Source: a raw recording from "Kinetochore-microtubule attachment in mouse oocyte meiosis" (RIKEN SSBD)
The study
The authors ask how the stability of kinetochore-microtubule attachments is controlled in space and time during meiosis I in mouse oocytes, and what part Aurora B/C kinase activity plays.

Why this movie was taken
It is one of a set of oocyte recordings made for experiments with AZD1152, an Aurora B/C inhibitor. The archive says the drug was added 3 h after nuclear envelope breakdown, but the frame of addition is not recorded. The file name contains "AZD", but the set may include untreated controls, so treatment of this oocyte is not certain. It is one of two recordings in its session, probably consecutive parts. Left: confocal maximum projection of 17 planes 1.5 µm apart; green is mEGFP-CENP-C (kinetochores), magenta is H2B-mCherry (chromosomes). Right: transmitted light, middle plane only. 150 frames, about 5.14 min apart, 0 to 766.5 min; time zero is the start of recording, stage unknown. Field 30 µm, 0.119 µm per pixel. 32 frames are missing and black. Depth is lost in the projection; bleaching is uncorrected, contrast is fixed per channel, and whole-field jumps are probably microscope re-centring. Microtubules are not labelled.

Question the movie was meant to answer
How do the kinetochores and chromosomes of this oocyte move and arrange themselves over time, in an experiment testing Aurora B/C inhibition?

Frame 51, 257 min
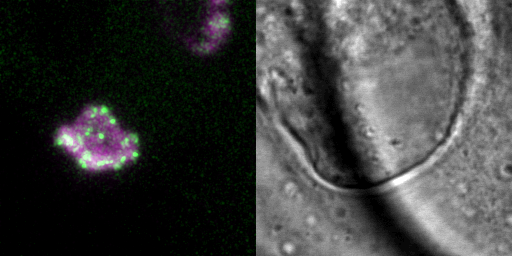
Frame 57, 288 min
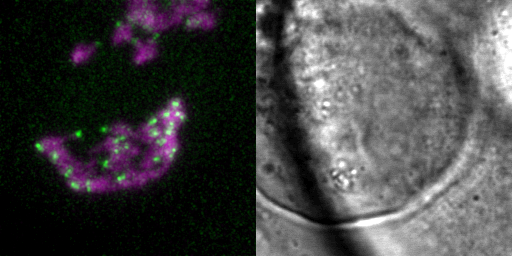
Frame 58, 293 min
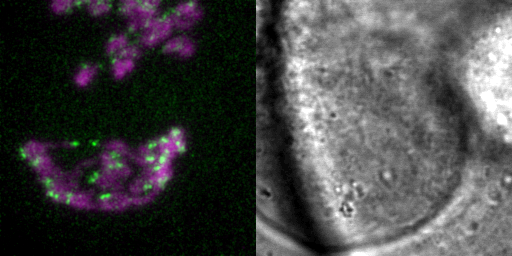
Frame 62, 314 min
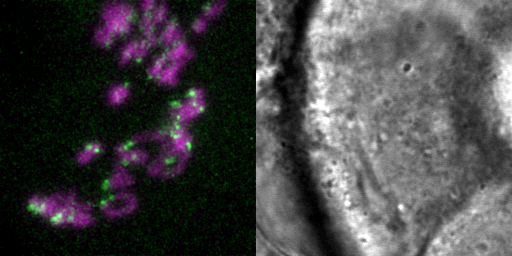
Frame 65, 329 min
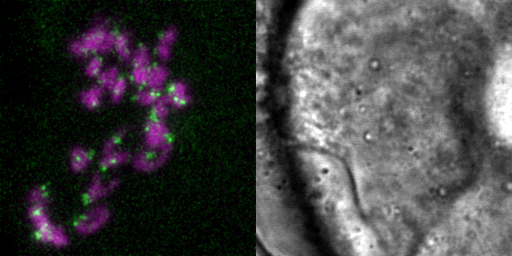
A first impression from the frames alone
Both homolog sets stay condensed, scatter and partly move back toward each other while the polar-body-like compartment disappears. Seen: after separating to about 22 µm (206 min), both sets loosen from about 262-273 min, scatter, and overlap in projection by 324 min. By eye, their centres go from at least 18 µm apart to about 13 µm. The compartment's boundaries fade and are gone by 360 min, leaving continuous granular cytoplasm inside an unmoved cell edge. Established: mouse oocytes lacking Aurora B and C activity can start and then retract a polar body (PMC3937256). Inference: the furrow regressed, and two chromosome sets entered a meiosis II-like state in one cytoplasm. The partial return of separated homologs is not explained by cytokinesis failure alone. It suggests loss of the central spindle or a new shared microtubule network.

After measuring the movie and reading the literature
One mouse egg appears to reabsorb its polar body
In one mouse egg from an Aurora-inhibitor experiment, the small cell budded off at the first division seems to open back into the egg about 3 h after the chromosomes part, a failure already known when Aurora B and C are blocked; the reported return of the chromosome sets toward each other is not shown and is probably an effect of depth and cropping.

The tests that would settle this case could not be run: there is no membrane, tubulin or midzone marker, no separate z-planes, no treatment record, and none of the three other movies reaches anaphase. Everything below concerns one oocyte.

After anaphase I near frame 38 a polar body forms. At frames 51-58 a sharply outlined compartment holds the brighter-kinetochore set and extends past the oocyte's edge. Its upper outline fades at 61-66, and the last cleft is crisp at frame 70 and missing at 71 in registered images. A detector for thin dark lines finds one of at least 7 µm in 12 of 13 frames from 57 to 70 and in none of 16 frames from 71 to 89. The bright version of that detector stays positive at 73-76; by eye only the granular halo beside the edge is elongated there, but this counts against a clean result.

The chromosomes give an independent sign. In 6 of 6 frames from 63 to 68, 37-51% of the lower set lay on or outside the edge band; in 13 of 13 frames from 71 to 85 none did. Between 68 and 71 the band held still while the outer side of the set moved about 4.4 µm inward. Later focus jumps barely change that distance. I infer, at about 70%, that the polar body reopened into the oocyte. An intact polar body lying above or below the filmed plane, perhaps shifting within the zona, remains the main rival (25%).

The return of the sets is not supported, and projection could have produced it. The 13 µm minimum falls at frame 76, when most of the oocyte set has slipped out of the stack; with it back the distance is 16.7-18.9 µm, against 18.0 µm at frame 70, with some frames clipped at the field edge. A cluster of the other set brightens as the oocyte set dims at 75-76, so they lie far apart in depth; a few steps do not follow this pattern. A real earlier approach in depth remains possible. Microtubules are unlabelled, so no mechanism was tested.

Staying condensed is ordinary, since mouse oocytes rebuild no nucleus between the divisions (established knowledge). About 20 chromosomes form the later plate (median 19 peaks in 49 frames); the other set does not visibly join it before leaving the field at 84-87.

The abstract does not mention cytokinesis and the paper was unavailable. Retraction after disrupting Aurora B and C is already published with labelled chromatin and likened to AZD1152 (PMC3937256). This oocyte's treatment is unconfirmed. What may be left as new is the unequal fate of the two sets, which one truncated recording cannot establish.

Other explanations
(a) Intact polar body above or below the oocyte, its membrane lost by focus change, chromosomes scattering as in an ordinary first polar body: about 25%. For: sets far apart in z, strong focus drift at 71-87, only one set in the later plate, bright lines still detected at 73-76. Against: one-interval cleft loss and inward shift past a stationary edge. A whole polar body rolling or collapsing within the zona could mimic that shift and is not excluded. (b) Rupture or lysis without fusion: about 5%. For: refractile granules beside the lower set from 71. Against: H2B and CENP-C stay bright and compact to 85. (c) For the 'return' alone: projection, field clipping and z-truncation, about 85%. (d) Shared microtubule network or lost midzone pulling sets together: under 10%; untested, and no lasting approach measured.

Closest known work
Nearest: PMC3937256 (opened): oocytes expressing dominant-negative AURKC, which disrupts Aurora B and C, begin to extrude polar bodies and then retract them (about 95% fail; Fig 8A, Movie S4, H2B-mCherry with bright field, every 20 min), described as reminiscent of ZM447439 or AZD1152. Same: extrusion then retraction, H2B and bright field, Aurora B/C context. Differs: construct instead of drug, 20 min sampling, no kinetochore marker; the passages read do not describe the two sets afterwards. Left as possibly new: only the unequal later behaviour of the two sets, in one truncated recording. PMC4534787 (opened): review; loss of Aurora B/C gives cytokinesis failure in meiosis I and polyploid oocytes, partly reproduced by high-dose inhibitors; no chromosome dynamics. PMC3878103 (opened): MKlp2 inhibition blocks polar body extrusion; no retraction in the passages read. PMC5268449 and PMC3179692: abstracts only, not opened.

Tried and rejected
Oil-drop brightness and dark-ring depth as a focus gauge: drifted and saturated, no calibrated z. Phase correlation as stage-motion correction: jumps at anaphase and 39-51 too large to chain. Total H2B as a count of sets: confounded by z-truncation and clipping. Bright-line detector: not specific, still positive at 73-76. Other movies as controls: all end before anaphase. A normal polar body merely out of focus was my first reading; demoted, not excluded, by checks. First script failed on a missing module.

